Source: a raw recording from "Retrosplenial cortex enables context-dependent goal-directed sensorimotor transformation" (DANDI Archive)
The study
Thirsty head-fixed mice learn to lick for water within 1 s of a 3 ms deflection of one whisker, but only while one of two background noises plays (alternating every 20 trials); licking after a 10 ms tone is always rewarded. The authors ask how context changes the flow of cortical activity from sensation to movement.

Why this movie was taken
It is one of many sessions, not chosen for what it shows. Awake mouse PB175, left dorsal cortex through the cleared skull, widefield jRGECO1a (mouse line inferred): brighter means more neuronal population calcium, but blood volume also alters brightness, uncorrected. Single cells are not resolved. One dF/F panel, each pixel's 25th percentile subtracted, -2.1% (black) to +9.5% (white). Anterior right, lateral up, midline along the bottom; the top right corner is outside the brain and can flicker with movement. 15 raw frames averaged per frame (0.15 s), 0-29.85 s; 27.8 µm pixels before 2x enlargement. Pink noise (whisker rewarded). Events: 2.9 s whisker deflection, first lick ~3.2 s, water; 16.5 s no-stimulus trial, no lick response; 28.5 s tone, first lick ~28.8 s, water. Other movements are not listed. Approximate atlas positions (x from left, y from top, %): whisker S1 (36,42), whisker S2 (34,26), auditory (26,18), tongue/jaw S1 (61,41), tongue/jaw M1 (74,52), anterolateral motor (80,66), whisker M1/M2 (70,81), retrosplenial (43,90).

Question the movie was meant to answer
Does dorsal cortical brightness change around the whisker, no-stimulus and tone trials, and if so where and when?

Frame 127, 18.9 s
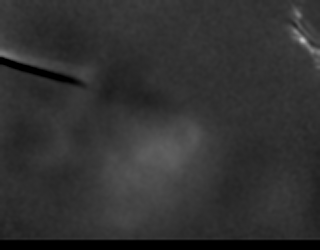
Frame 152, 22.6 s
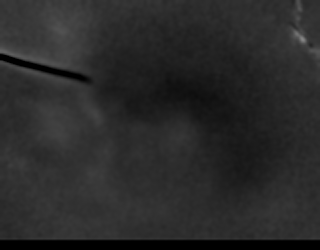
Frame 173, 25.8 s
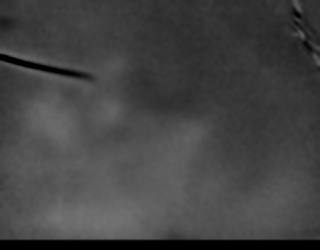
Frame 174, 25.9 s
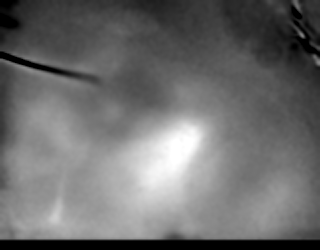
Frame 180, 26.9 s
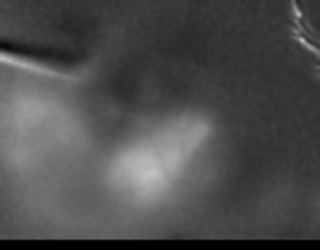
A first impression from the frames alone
Probable visual cortex switches off as a sharp-edged field for about 1 s, then rebounds. Seen: at 20.7-21.6 s a compact field falls below the display minimum (-2.1%), with a steep border (21.3 s) while neighbouring cortex stays near baseline. It leaves the floor within about 0.15 s and is a bright patch by 22.1 s. Known: blood volume normally changes more slowly and spreads more widely, and jRGECO1a can only fall below baseline if ongoing activity existed. Inference: a local off-period confined to one area, or loss of visual drive (eye closure, gaze shift, light change), followed by rebound firing. It is the largest negative event in the movie and matches no listed event.

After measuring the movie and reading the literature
Visual cortex patch dims for one second
In awake mice, calcium brightness over the region where visual cortex should lie sometimes dips for a fraction of a second to about a second; the event noticed here is a large example of dips seen in all five calcium clips, and they look like the low points of ordinary ongoing activity rather than a separate switched-off state.

What speaks against a 'switch-off' comes first. No spikes, EEG, eye video or haemodynamic channel could be checked, and the depth is clipped. In 4 of 5 calcium clips the posterior troughs are no deeper, and in 5 of 5 no longer, than phase-randomised versions of the same traces. So the data show dips in a fluctuating signal, not a distinct off-state.

The dip itself is real. At 20.7 s a field behind whisker S1, where primary visual cortex should lie, falls from about +2.4% (20.1 s) to the display floor of -2.1%. It stays near the floor to 21.6 s, is at baseline at 21.75 s and at +2.5% by 22.2 s. No listed event coincides and the movement corner is quiet. But neighbouring cortex was not all at baseline: until about 21.15 s whisker S1 and retrosplenial cortex also fell, and the field is compact mainly from 21.3 s. Its edge is exaggerated by clipping, it fills in gradually before the last step, and its rebound is unexceptional. The same field reaches the floor four more times in this clip.

With one mask and one criterion, posterior dark patches number 4, 7, 8, 5 and 4 in the five calcium clips (28 in total, four mice) and 0 in the one tdTomato clip; 25 remain when the rest of cortex is near its own median. This makes blood volume, motion or stray light unlikely as the cause, with the limit of a single control clip from another mouse. Averaging 15 frames and subtracting a percentile cannot create a 4% fall and recovery; they can shift zero and hide fast structure.

The cause is untested. I favour ordinary, spatially structured ongoing activity at a low point. Preference for quiet frames holds in only 2 of 5 clips. Coupling with retrosplenial cortex is strong in 2 of 5 and also strong in tdTomato. My earlier claim that a patch travels from frontal to posterior cortex in PB186 is withdrawn: fixed sites show anterior spread, near-global darkening, then two separate patches. Loss of visual drive remains possible for single events.

The passages of the source paper that I read do not report it; its analyses are trial-aligned or seed-based, and the listed seeds include no visual area. The nearest opened paper, PMC5401891, states that silent/active slow waves of hundreds of milliseconds occur in resting awake mice, including visual cortex, and can be local. Voltage imaging shows whole-V1 hyperpolarising cycles (PMC12894671). What is left as new is modest: such dips are visible as compact patches in awake widefield jRGECO1a data.

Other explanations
1. Loss of visual drive (eye closure, gaze shift, light change), about 15% for this event. For: probable V1 position; human V1/V2 dips and overshoots around blinks or blanks (PMC5102580, abstract only). Against: the early phase also involved whisker S1 and retrosplenial cortex; similar patches occur outside visual cortex. Untested without eye video.

2. Hyperpolarising phase of 3-5 Hz visual-cortex oscillations, about 5-10%. For: V1-RSC zero-lag r 0.52-0.54 in 2 clips (PB185, PB186); second PB175 clip alternates -2.38, -0.01, -2.50, +1.02, -2.44, -0.08% in successive 0.15 s frames, which is close to the sampling limit so the true frequency may be aliased. Against: r 0.22 in both PB175 clips, -0.20 in PB176; tdTomato itself gives 0.90, so coupling is not specific; this trough stays down 1.05 s with no visible cycle, though 0.15 s averaging would erase 5 Hz.

3. True local sleep, about 5%. The main-movie mouse licked ~0.3 s after the 28.5 s tone although the posterior field was floored at 28.35-28.5 s; posterior cortex need not matter for that lick. No EEG/EMG.

4. Haemodynamics, motion or stray light, under 5%. Against: 0 patches in tdTomato, speed, low movement proxy. Limit: 1 control clip from 1 other mouse.

5. Processing. Clipping makes the flat black and exaggerates the edge; subtracting each pixel's 25th percentile sets where zero lies, so 'below baseline' is relative to this clip. Neither creates the ~4% fall and recovery. 15-frame averaging cannot create it but could hide faster structure.

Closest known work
Nearest: PMC5401891 (Shimaoka 2017; opened, keyword passages). Introduction: slow waves, silent/active alternations each lasting hundreds of ms, occur in mice in resting wakefulness including visual cortex (citing Polack 2013) and may be locally restricted (citing Poulet & Petersen 2008; Gentet 2010). Same: local low phases, timescale, wakefulness. Differs: their own data are voltage imaging during emergence from barbiturate and target depolarising waves. Left as new: only that such dips are visible as compact patches in awake widefield jRGECO1a, in 5 clips.

PMC12894671 (White 2026; opened, keyword passages): awake cortex-wide voltage imaging; spontaneous V1 5-Hz bouts (median 0.54 s); whole-V1 hyperpolarisation shown for evoked cycles; oscillations co-occurring in RSC. Differs: rhythmic, not a 1 s calcium trough.

PMC12632314 (Driessen 2025 preprint; opened, keyword passages): induces local OFF periods in awake mice; cites sporadic spontaneous 'local sleep' in awake rats after extended wakefulness (Vyazovskiy 2011). Differs: electrophysiology, sleep pressure.

PMC5883328 (opened, keyword passages): arousal depolarises then hyperpolarises V1; slower, tied to running or pupil.

PMC5102580 and PMC6510533 (abstracts only): blink/blank responses in human V1/V2; ongoing fluctuations largely bilateral, less so in monocular V1.

Ten searches found no paper describing these compact negative calcium patches, which is weak evidence of absence.

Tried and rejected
Travelling patch (PB186, 28.65-29.85 s, 1 of 5 calcium clips): the moving centroid is misleading. Darkness spreads over the anterior half in frames 192-196, then nearly the whole line of sites is at -4.7 to -4.9% at once (29.25 s), then frontal and posterior patches are separate and the frontal one fades first. No travel into posterior cortex is shown.
Discrete off-state: not separable from phase-randomised surrogates in 4 of 5 clips for depth, 5 of 5 for duration.
Specific rebound: rejected. Sharp anatomical border: rejected as evidence.
Neighbours at baseline throughout: rejected for 20.7-21.15 s.
Quiet-state dependence: 2 of 5 clips for, 3 of 5 against or slightly against.
V1-RSC coupling: 2 clips strong, 2 weak, 1 negative; tdTomato 0.90.
The first dark-patch count (17-43 against 0) used a smaller mask for tdTomato and did not require an absolute fall; replaced by a check. Raw posterior local minima (-2.7 to -4.0%) include moments when the rest was bright, notably in PB176.
Stimulus locking: no listed event at 20.7-21.6 s.

